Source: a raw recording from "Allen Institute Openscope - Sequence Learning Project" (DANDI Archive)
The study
Head-fixed mice on a running wheel passively watch three 2 s greyscale natural movie clips (A, B, C) while four visual cortical areas are imaged at two depths each. It asks whether cortical neurons come to predict a learned sequence, and whether this is common to several areas.

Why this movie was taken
It is one of many recordings, not chosen for what it shows, and may be uneventful. It covers a switch to random order after 500 A-B-C repeats; two earlier training sessions are on record. Awake male mouse 686381 (132 days, Cux2-CreERT2;Camk2a-tTA;Ai93) expresses GCaMP6f in upper-layer excitatory neurons; it brightens when a cell fires. Two-photon imaging, lateromedial visual cortex (LM), 183 µm deep. Left: fluorescence. Right: dF/F against each pixel's clip median, 0 to +32%; flickering speckle is noise. 142 frames over 59.33 s, 4 raw frames averaged each (about 0.4 s); 1.21 µm per pixel; motion-corrected, smoothed. Random order begins at 8.8 s; grey screens start at 12.8, 20.8, 22.8 and 52.8 s. Running averages 22 cm/s at 9-12 s and 4 cm/s or less otherwise.

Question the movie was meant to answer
Which cells, if any, change in fluorescence, when, and does this relate to clip identity, the order change, grey screens or running?

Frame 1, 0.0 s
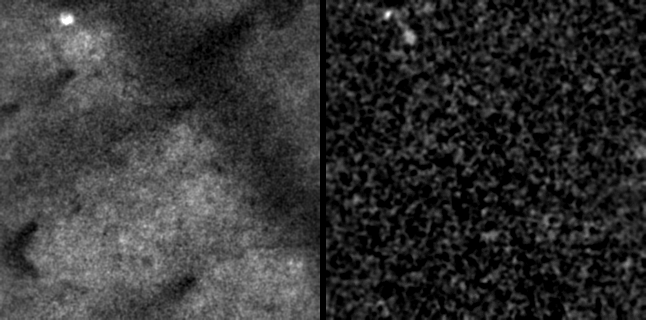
The tissue is a sheet of upper-layer cortex in LM, a higher visual area. Its excitatory neurons receive input from primary visual cortex and other areas, and they excite one another under the control of inhibitory cells, which are unlabelled here. Spikes open calcium channels, calcium binds GCaMP6f, and fluorescence rises quickly, then decays over several hundred milliseconds. Each 0.4 s frame therefore reports bursts of firing better than single spikes.

Most of the baseline signal is diffuse, probably from densely packed dendrites and axons with few distinct resting cell bodies. The broad dark bands are probably shadows of surface vessels absorbing light, and the small dark gaps are vessels within the plane.

The mouse is barely running and is still seeing the well-practised A-B-C order. If neurons here carry a prediction, the coming random order could change their responses, but the running bout at 9-12 s overlaps that switch and could also change them.

For now activity is sparse. One compact, very bright body, probably a soma, is above its median along one edge, and a second soma-sized spot a few tens of micrometres away is also raised. Elsewhere no cell stands clearly above noise. A single frame cannot tie either signal to a clip.

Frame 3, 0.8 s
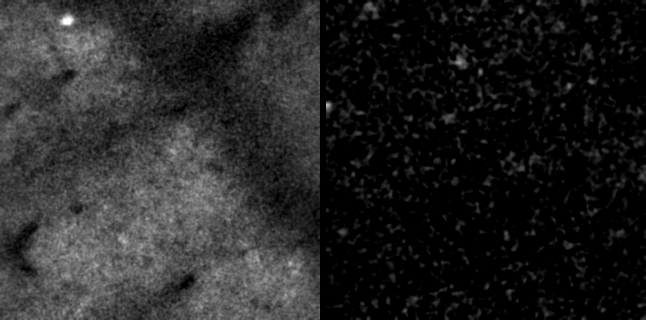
LM stays sparsely active, with no cell sustaining a response as the practised sequence passes from clip B to clip C. The second soma-sized signal and the edge of the very bright body, both raised about 1.2 s into B, have fallen by 0.4 s. A patch near the middle of the field then rises and is lost by 0.8 s, when C begins and a weaker signal appears among the upper cells. GCaMP6f decays fast enough for a brief burst to fit within about a frame, so these are probably different neurons firing a few spikes in turn. Each is faint and seen once here, so noise is not excluded.

The diffuse signal also falls below its median, by about 4%. Less neuropil firing could do this, as could a small change in focal depth. Sideways displacement cannot: the tissue stays in register to within a fraction of a micrometre. The one-edged rise on the bright body is therefore more likely to be firing by a cell partly hidden behind it than displacement. Nothing yet can be tied to a clip or to running.

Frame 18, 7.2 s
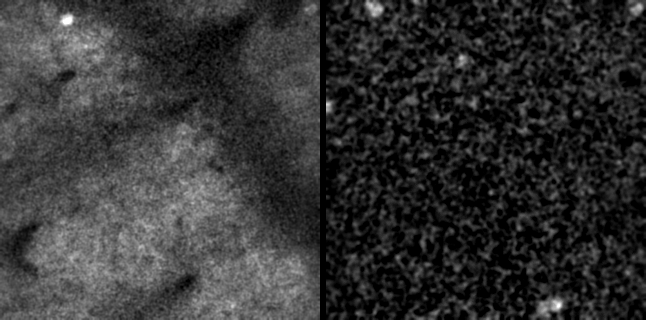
LM neurons now fire in brief groups, each at its own moment of the practised clips. At 2.5 s, late in C, two lower-central cells rise with a left-of-centre cell and a right-edge signal. At 3.4 s, 0.6 s into A, a ringed soma directly below the very bright body fires strongly with a lower cell; both are visible in raw fluorescence, so real bursts are likely. Beside the bright body, another neighbour brightens at 2.9 s, is gone by 4.2 s, and brightens more strongly at 5.9 s, so it fires in A and then B. The bright body's edge rises again at 5.9 s, 1.1 s into B, the same phase as at 0.0 s, while the tissue holds its position. That favours a hidden neuron driven by B over displacement.

By 7.2 s, 0.4 s into C, a different set is raised: a pair at the lower right, a cell at the upper right corner, and three sites already faintly raised at 0.8 s, including the one among the upper cells. Both moments follow C's onset, which weakens my earlier noise reading. These cells may prefer C's opening, but two passes are not tuning.

The diffuse signal dips at 4.2 s, late in A, and recovers, perhaps from shared neuropil activity or slight depth movement. Neither running nor random order has begun.

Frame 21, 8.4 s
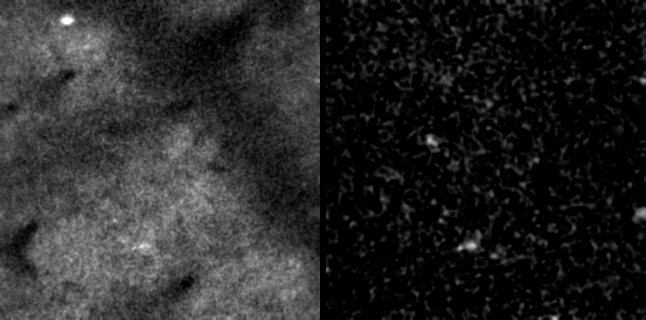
LM neurons keep firing in short, separate bursts, and the set active at 7.2 s gives way to others while the practised order is still running. The upper cells and the upper right corner cell are back in the noise by 7.6 s. One of the lower-right pair lasts into that frame, joined by a strongly raised cell at the lower border, and both have largely faded by 8.0 s. By 8.4 s a lower-central cell is bright enough to show in raw fluorescence, with a left-of-centre cell above it and weaker signals at the right edge.

All this falls within C. The 8.4 s group is the one that fired at 2.5 s, and both times are about 1.6-1.7 s into C. Different cells are therefore probably driven by different moments of the clip, as neurons in visual cortex often are by natural movies, although two passes remain few.

The diffuse signal sinks a few per cent over the clip, from weaker neuropil input or slight depth movement. None of these changes can be a response to random order, which has not started.

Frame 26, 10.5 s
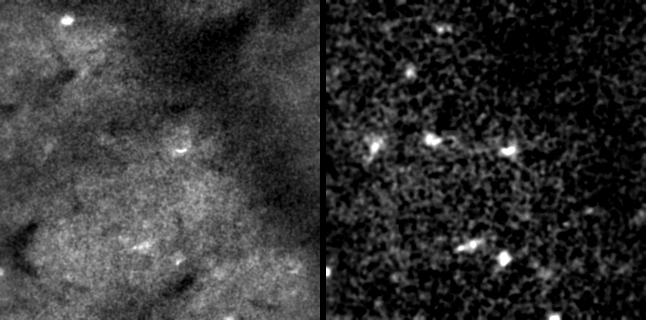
LM replays clip C with larger responses as running begins, and it does not jump at the order switch. Random order opens with C straight after C at 8.8 s, when only faint signals remain. By 9.3 s a lower-right cell fires strongly with upper-left and lower-border cells; all three are still bright at 9.7 s, when the lower-border cell peaks. By 10.1 s the field is nearly quiet, as it was at the same moment of the previous C. Then, at 10.5 s, about nine sites rise together, including three in a row across the middle and two lower-central, several bright in raw fluorescence.

The order repeats earlier passes through C: lower-right and lower-border cells first, then the lower-central cells, the left-of-centre cell and a lower-border site about 1.6-1.7 s in. Image content therefore probably sets the timing. Amplitude differs: the lower-right cell reaches about 45% dF/F against 23-24% in the two earlier C passes, and two cells of the middle row were silent then. Running raises visual responses of excitatory neurons in mouse V1 (PMC5030095), so it may supply this gain, but an unexpected repeat of C is not separable here. Sideways movement is too small to create these cells.

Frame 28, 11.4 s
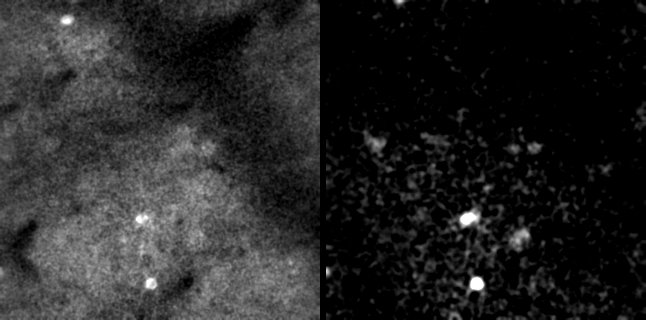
LM activity passes from C's late group to A's early group while the mouse is still running. The two lower-central cells lose nearly all their signal by 10.9 s, just after A begins. Three cells of the middle row stay bright, joined by a neighbour at the right end that also shows in raw fluorescence, and a cell at the left edge flares. By 11.4 s these are much fainter, as expected when firing stops and calcium bound to GCaMP6f decays. Two other lower cells are now strongly raised, to 52-63% dF/F, with a dimmer one to their right. The lowest has a ring-like outline, as expected for a soma with a GCaMP-free nucleus.

The lowest cell also fired, about four times more weakly, 0.6 s into A at 3.4 s, so A's opening scenes probably drive it and running may amplify it. A follows C in the practised order too, so surprise at the transition is not needed.

The diffuse signal peaks at 10.5-10.9 s, then falls, by about 5% in the upper field and more along the shadow of the surface vessel, but hardly at all below. Running alters blood volume enough to change even activity-independent fluorescence in two-photon imaging (PMC12119086), so vessel dilation is a likely cause, with depth movement possible.

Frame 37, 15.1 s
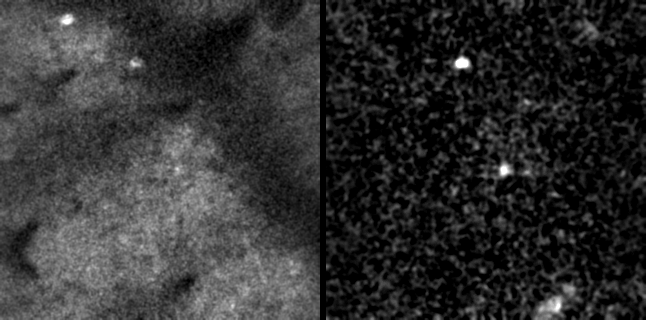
LM neurons respond to grey with their own group, so loss of the image is itself a drive. One lower cell stays bright at 11.8 s, with new signals at the lower border and right edge; by 12.6 s these give way to a lower-left cell and two faint central ones, all late in A. A different lower-left cell is already up at 13.0 s, in the first frame after grey onset. It peaks at 13.5 s and decays through 14.3 s, as expected for a brief offset response and slow calcium clearance. A ring-shaped soma to the right of centre fires strongly at 13.9 and 14.3 s, over a second after onset, and is fading by 14.7 s. Its delay fits a late response to losing the image, spontaneous firing or internally driven firing; one grey period cannot separate these or show prediction.

C returns at 14.8 s, and by 15.1 s an upper cell, a central cell and the lower-right group are up. The upper cell is two to five times brighter than in the earlier passes through C, perhaps because grey let its input recover from adaptation. The diffuse signal, lowest at 12.6 s, is back near its median, from renewed visual drive, vessels returning to rest, or both.

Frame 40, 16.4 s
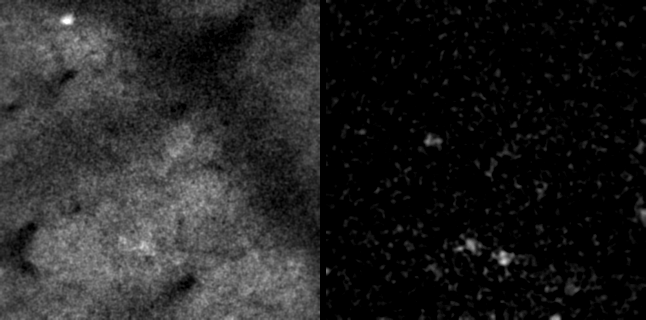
LM neurons replay the succession seen at 7.2-8.4 s, now under random order and with almost no running. The upper and central cells lose most of their 15.1 s signal by 15.6 s. One of the lower-right group grows brighter, joined by a lower-border site and an upper-left cell, before these fade by 16.0 s, leaving one weak signal nearby. By 16.4 s two lower-central cells rise, with weaker sites left of centre, at the lower border and at the right edge.

The clip is again C, and order and timing match its earlier passes to within about a frame, so repeated visual drive is now much likelier than spontaneous firing. Lower-central firing about 1.6 s into C needs neither running nor practised order, which favours response to image content over sequence prediction.

The diffuse signal sinks again late in C, as it did at 8.0-8.4 s, perhaps from clip-linked neuropil activity, though depth movement remains possible.

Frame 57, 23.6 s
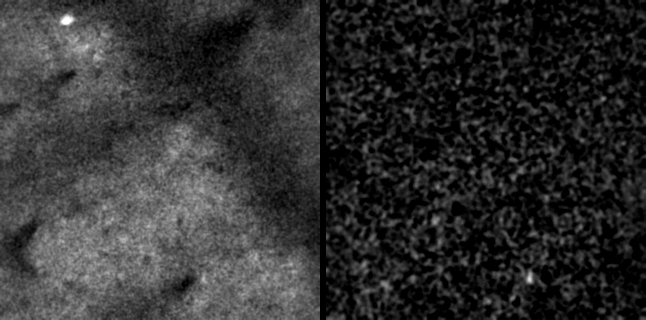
LM neurons fire reliably when the screen turns grey, and several now repeat their timing. The lower-left cell that answered the first grey is up again at 21.0 s, in the first frame after onset, peaks at 21.5 s and then decays steadily. Two ringed somata at the right rise at 21.5 s, and the ring-shaped soma of 13.9-14.3 s joins them at 21.9-22.3 s, about 1.1 s after onset, with the same amplitude as before. This match, with little running, weakens my spontaneous reading; a delayed response to losing the image or internally timed drive fits better, but two cases do not show prediction.

When a second grey follows at 22.8 s the lower-left cell merely goes on fading, so it reports the change from image to grey rather than each grey trial. By 23.6 s only a small lower site and traces stand out.

Before grey, two successive A clips bring similar responses: a left cell with a lower-border site at 17.7 and again at 19.8 s, and a lower-left cell at 20.6 s that also fired late in A at 12.6 s. The ringed soma below the very bright body fires only in the second, at 19.4 s, so the drive is repeatable but not fixed. The diffuse signal rises in grey, from neuropil activity or depth movement.

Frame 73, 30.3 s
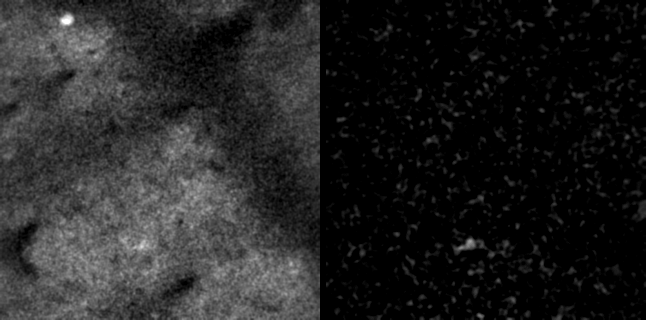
LM neurons run through the succession of clip C twice more, with clip B between, strengthening the case for drive by clip content. At 24.8 s C ends the grey and the upper cell fires with a central one; by 25.2 s the upper cell is at its brightest so far, about 68% dF/F, with two lower-right cells. One lower-right cell lasts to 25.7 s beside a lower-left cell, and at 26.5 s the two lower-central cells rise with the left-of-centre one. C begins again at 28.8 s: the upper cell returns at 29.0 s with upper-border, corner and left-edge sites, the lower-right cell at 29.5 s, and a lower-central cell by 30.3 s, with a weak right-edge signal.

The upper cell has stayed silent at the openings of A and B, so it prefers C rather than clip onset in general. It was brightest in the two C clips that followed grey, at 15.1 and 25.2 s, which suggests release from adaptation, though two cases are few.

During B, a ringed neighbour of the very bright body fires at 27.8-28.2 s while the body's edge rises, as at the same phase of B at 0.0 s. Left-central and lower-border cells follow at 28.2 s.

The diffuse signal is low at 26.9 and 30.3 s, around the end of C, so neuropil may follow the clip; depth movement may contribute.

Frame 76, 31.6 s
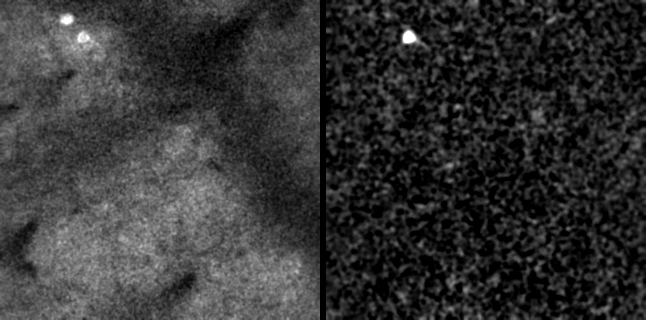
Two neurons near the very bright body fire in quick succession as clip B opens, the strongest signals since the upper cell at 25.2 s. The lower-central cell fades through 30.7 s as calcium clears, while a left-of-centre site stays up and is then lost. At 31.1 s a compact neighbour on one side of the bright body rises and is clear in raw fluorescence; it is the cell that fired at 5.9 s, also in B. By 31.6 s that neighbour is gone and another, about 25 µm from the bright body, is strongly raised. Its ring-like outline fits a soma with a GCaMP-free nucleus rather than a displaced copy of the solid body. The first neighbour's loss within one frame implies a very short burst.

They peak about 0.3 and 0.8 s into B. The ringed one also fired 0.6-1.4 s into the previous B, so image-driven firing is likelier than spontaneous for that cell; the other varies in its timing between repeats. Running is low and no grey screen is near.

The diffuse signal rises across the field as B opens, probably from neuropil input to the new clip, although a change in focal depth could add to it.

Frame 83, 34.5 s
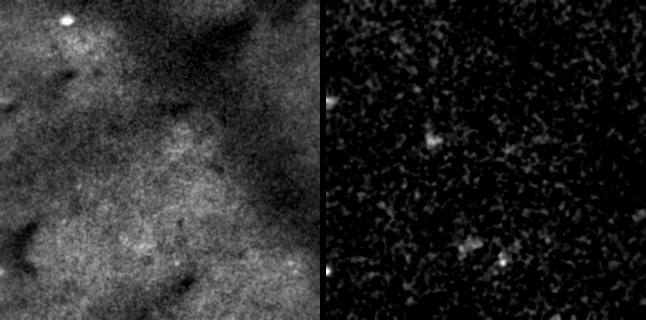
LM neurons finish B and go through the C succession again, in random order with little running. The ring-shaped soma weakens at 32.0 s, when the very bright body's edge rises as in earlier B clips, and is gone by 32.4 s, consistent with calcium clearing after one burst. Weak left-side and central cells span 32.4-32.8 s, late in B, where similar ones appeared at 28.6 s and 0.4 s.

C begins at 32.8 s. The upper cell and a lower-right cell are up by 33.2 s; the lower-right cell still shows in raw fluorescence at 33.7 s, with a lower-border site, and only a trace remains by 34.1 s. By 34.5 s two lower-central cells rise with a left-of-centre cell, a left-edge cell and a weak right-edge signal. These moments, 0.4-0.9 and 1.7 s into C, match the earlier passes, favouring image-driven firing over prediction.

The diffuse signal is high early in C and sinks late again, so neuropil probably follows the clip. One of the two left-edge signals also recurred around the end of earlier C clips, at 10.5-10.9, 16.8 and 26.5-26.9 s, so it is probably a neuron rather than movement; the other could be either.

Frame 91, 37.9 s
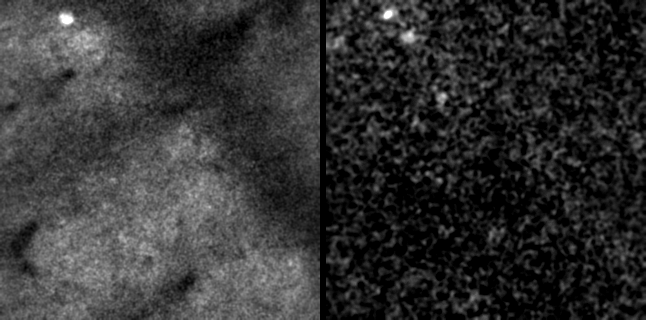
LM activity falls to near silence through most of an A clip, then returns with a B group. The lower-central pair is gone by 34.9 s, while the left-of-centre cell stays bright and a cell right of centre joins it, as A begins. A lower cell and then a lower-border cell rise only weakly at 35.3-35.8 s, by 36.2 s nearly every cell is in the noise, and at 36.6 s only weak lower-left and lower-border sites appear. The lower-central pair does not return 1.4-1.8 s into A, as it does in C, which supports selectivity for content. A's own lower cells, so strong during running at 11.4 s, respond little here, so their drive depends on state or varies between repeats.

At 37.4 s a soma-sized neighbour of the bright body rises, strengthening at 37.9 s with a weak site farther below. It is the ringed soma that fired at 27.8-28.2 and 31.6 s, and each time the clip was B. The bright body's edge rises at 37.9 s, 1.1 s into B, also as in earlier B clips. Since the tissue keeps its position, a partly hidden B-driven neuron is likelier than a shift.

The diffuse signal sinks late in A too, then rises in B, so neuropil probably follows each clip in its own way, with depth movement possible and little running.

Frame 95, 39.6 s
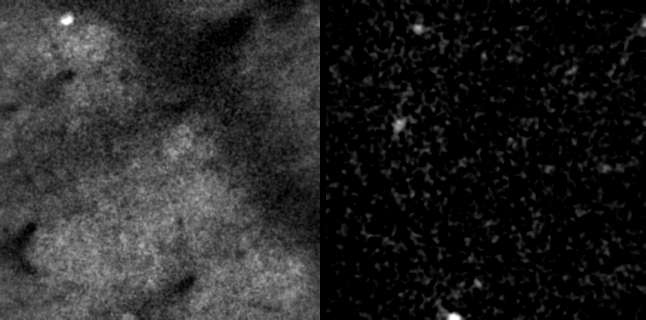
LM neurons keep firing in a rapid relay, with no cell staying active across the interval. The neighbour of the bright body is silent by 38.3 s, when a lower-right cell rises and lasts through 38.7 s. There, at the end of B, it is joined by a weaker cell near the middle and a much stronger left-side soma, which also shows in raw fluorescence and so probably fired a real burst. The left-side soma was weakly raised near the end of earlier B clips, at 0.4, 28.6 and 32.4-32.8 s. By 39.1 s only a faint site near the central one remains. At 39.6 s a different set appears: a strong lower-border cell, also visible in raw fluorescence, a left-of-centre cell, and a site near the bright body.

The change falls where A replaces B at 38.8 s, so new scenes probably recruit the new group. The same lower-border and left cells fired together about 0.9-1.0 s into A at 17.7 and 19.8 s, so this is A's group. The lower-border cell lies some 40 µm from the one that fires in C, and the absence of C's lower-right cell is expected.

The diffuse signal drops as A begins. Depth movement may exaggerate how abruptly cells vanish.

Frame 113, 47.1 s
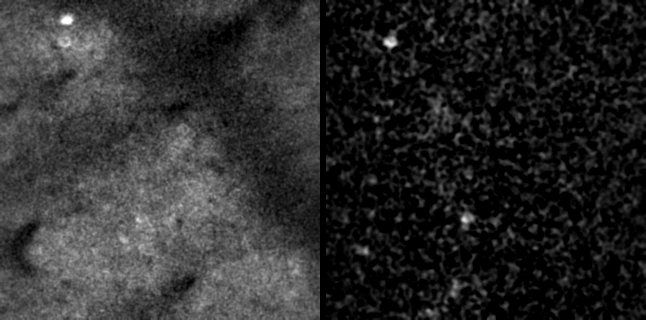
A small group of LM neurons fires together early in separate A clips, pointing to shared visual drive. At 43.3 s the ring-shaped soma directly below the very bright body rises with a lower-central cell and one farther down; at 47.1 s the first two appear again in the same places, the soma stronger and clearly ringed in raw fluorescence. These moments are 0.5 and 0.3 s into A. The soma also fired about 0.6 s into A at 3.4 and 19.4 s, but not in every A, so the response is selective without being reliable. This lower-central cell lies about 30 µm from those that fire late in C.

Other cells take turns. A lower-right cell is up at 40.8 s as B begins, and at 41.7-42.1 s the ringed neighbour seen in earlier B clips fires strongly, with a left-edge cell. Late in A at 44.6 s two lower sites rise with another left-edge signal; one of them fired late in A at 12.6 and 20.6 s. A lower soma is up at 45.4 s, early in the next A. At 46.3 s a cell right of centre, faint at 45.9 s, reaches about 47% dF/F, the strongest of these. It did not fire so late in the earlier A clips, so spontaneous or internally driven firing is likely for this one.

The diffuse signal dips late in each A and rises in B, from neuropil input or depth movement.

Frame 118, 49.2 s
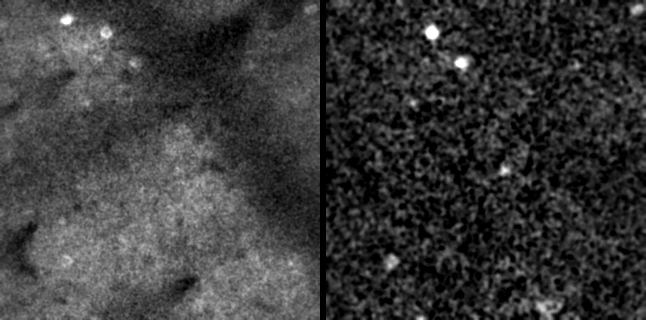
LM neurons fall almost silent late in A, then a new group fires together as C opens. The ringed soma and lower-central cell dim at 47.5 s and are lost by 48.0 s, consistent with calcium clearing after brief firing. Weak right-side and lower-border signals at 47.5 s do not last, and little stands out through 48.8 s. The late lower pair of 44.6 s does not return, although that clip was A too, so responses vary between repeats.

By 49.2 s, 0.4 s into C, two neurons fire strongly, both clear in raw fluorescence and one ringed, with weaker central, lower-left, lower-border and upper right corner cells. One is the upper cell that has fired at C's onset since the start of the movie, and the central cell accompanied it at 15.1 and 25.2 s, so C's opening scenes probably recruit them. The other, nearer to the very bright body, has not fired clearly in earlier passes through C, so it is not simply locked to the clip.

The diffuse signal, lowest at 48.0 s, rises with C's onset, mostly from neuropil drive if earlier clips are a guide; movement alone would not explain such strong, discrete cells.

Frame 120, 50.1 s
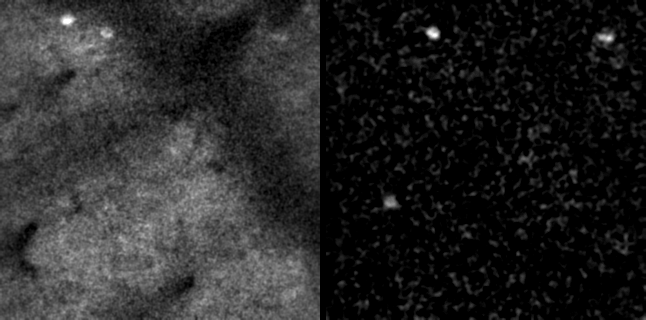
LM neurons hand activity on at different speeds as this C clip unfolds. The nearer neighbour of the very bright body strengthens to a peak of about 76% dF/F at 49.7 s, with a filled outline, and is dimmer and ringed again by 50.1 s, so it probably fired on past its first burst before calcium began to clear. The upper cell farther away is lost by 49.7 s, along with the central, lower-left and corner signals. Both the upper and central cells also fell away within about a frame of their peaks in earlier C clips, so a very short burst at C's onset explains this without movement.

Meanwhile an upper-right cell, distinct from the corner one, and C's lower-border cell flare at 49.7 s. The former then fades, the latter is gone, and a cell at the left gains on a weak start.

The lower-border cell keeps its usual place about 0.9 s into C, but its lower-right partner is only weakly raised, at about 11% against 23-45% in earlier passes. Individual cells therefore drop out of a repeat while the overall order holds. The neighbour's strength in this one pass is as likely to be spontaneous or internally driven as visual.

The diffuse signal falls from its peak at C's onset, as in other C clips.

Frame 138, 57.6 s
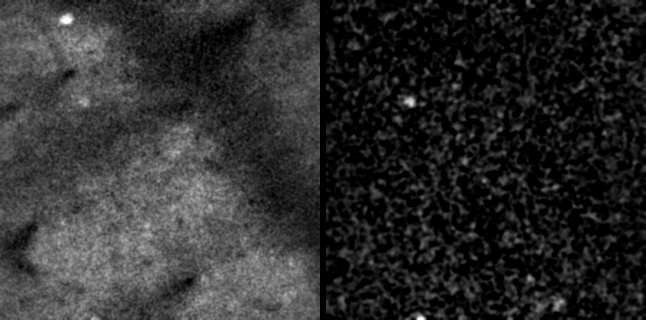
LM neurons complete one C succession, run through a second, and then answer grey as before. At 50.5 s two lower-central cells rise with left-of-centre and right-edge signals, 1.7 s into the C begun at 48.8 s. C follows directly: at 51.3 s the lower-right cell and the lower-border site fire together, and by 52.6 s these have given way to a lower-central cell with a faint right-edge signal.

Grey begins at 52.8 s. The lower-left grey cell is up at 53.0 s, peaks at 53.4 s at about 37% dF/F and decays through 54.3 s, as in both earlier changes from image to grey, and a second cell, right of centre and low in the field, joins it. The ring-shaped soma stays silent. This grey followed C whereas the two that drove it followed A, so its firing may depend on the preceding clip, or simply be unreliable.

No cell stands out at 55.1 s as A begins, and A's lower cells respond only weakly at 55.5 s. C starts at 56.8 s: the upper cell fires at 57.2 s, and by 57.6 s the lower-border site of 51.3 s returns, the lower-right cell weakly, with the compact upper-left soma below the bright body, also seen at 9.7 and 29.5 s in C.

The diffuse signal is low at 52.2 s and at 56.0-56.4 s, again late in clips, probably with neuropil input, though depth movement could add.

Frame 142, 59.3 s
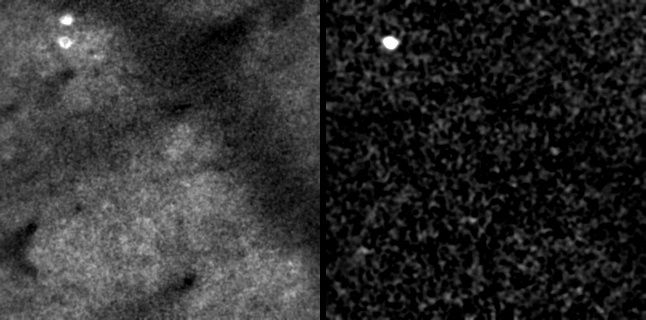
LM neurons complete another C succession, then one fires strongly as A opens. The compact soma, lower-right cell and lower-border signal from 57.6 s are gone by 58.1 s, leaving a weak upper-right patch. At 58.5 s a lower-central cell rises with a right-edge signal, 1.7 s into C. With little running, order still random and no grey screen, image content remains the likeliest drive.

By 58.9 s only weak sites and a left-edge signal remain, the latter at the time it has often followed C. At 59.3 s, 0.5 s into A, the ringed soma directly below the very bright body brightens steeply to about 51% dF/F, its strongest response in the clip, consistent with a large burst. It is the cell that fired at 3.4, 19.4, 43.3 and 47.1 s, every time early in A. Its lower-central partner from 43.3 and 47.1 s is not clearly active, so group members respond independently from repeat to repeat.

The diffuse signal dips late in C and recovers by 58.5 s, from neuropil drive or depth movement. Nothing here requires sequence prediction.

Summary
LM's upper-layer excitatory neurons work as a sparse relay that follows the screen. Visual and local inputs make a few cells fire, calcium binds GCaMP6f and fluorescence decays within about a second, so activity passes from group to group against a diffuse neuropil signal that also follows the clips.

Each clip has its own group. In C, an upper cell fires at onset, lower-right and lower-border cells by 0.4-0.9 s, and lower-central, left-of-centre and right-edge cells at 1.5-1.8 s (2.5, 8.4, 10.5, 16.4, 26.5, 30.3, 34.5, 50.5, 52.6 and 58.5 s: all ten C clips). In B, a ringed neighbour of the very bright body fires strongly, as at 27.8, 31.6 and 41.7 s. In A, another ringed soma fires early, but only in some repeats (3.4, 19.4, 43.3, 47.1 and 59.3 s). When grey replaces an image, a lower-left cell fires at once (13.0, 21.0 and 53.0 s) and others about a second later.

Random order began at 8.8 s without an abrupt change. During running the same C and A cells fired at their usual moments but mostly harder, and a few extra cells joined at 10.5-10.9 s.

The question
Individual cells change, in brief bursts, and clip identity explains most of it. Comparing each presentation with the others identifies A, B, C or grey in 29 of 29 complete presentations, against about 7 when labels are shuffled. The order change has no separable effect: C's succession is the same before and after it, whichever stimulus came before. Running at 9-12 s coincides with responses of 52-63% dF/F in A's lower cells, against typically 8-17% and at most 33% in other A clips. That fits a gain increase, but it is one bout beside the switch. Grey drives a repeatable response at each change from image to grey, not when grey follows grey. Some strong bursts, at 46.3 and 49.7 s, do not repeat with their clip. Nothing here requires prediction, and one minute cannot exclude it.

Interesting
First, different cells mark successive scenes of a clip in a fixed order. I am confident of the recurrence, fairly confident that scenes cause it. Shifting or reversing scenes within a clip would tell: scene-driven cells should move with their scenes, clock-like ones should not.

Second, the grey response has two parts. A lower-left cell answers all three changes from image to grey within one frame. A ringed soma fires 1.1 s after onset in the two greys that follow A (13.9 and 21.9 s) but not in the one that follows C. Memory of the preceding clip, internal timing or chance could explain this; confidence is low. Many greys after each clip, at varied lengths and with pupil recorded, would separate these.

Third, C's upper cell was brightest when C followed grey (51 and 68% dF/F, against 10-35% otherwise), which suggests release from adaptation, on two cases. Varying the grey duration would test it.

Fourth, one body stays very bright and filled, and steady apart from one edge, which rises about 1 s into every B and in no other clip. A B-driven neuron partly hidden behind it is likely. GCaMP in the body's nucleus, from overexpression or poor health, is a guess; an off-centre soma or a non-neuronal autofluorescent body are alternatives. A depth stack, imaging at a wavelength that does not excite GCaMP, and histology would tell.

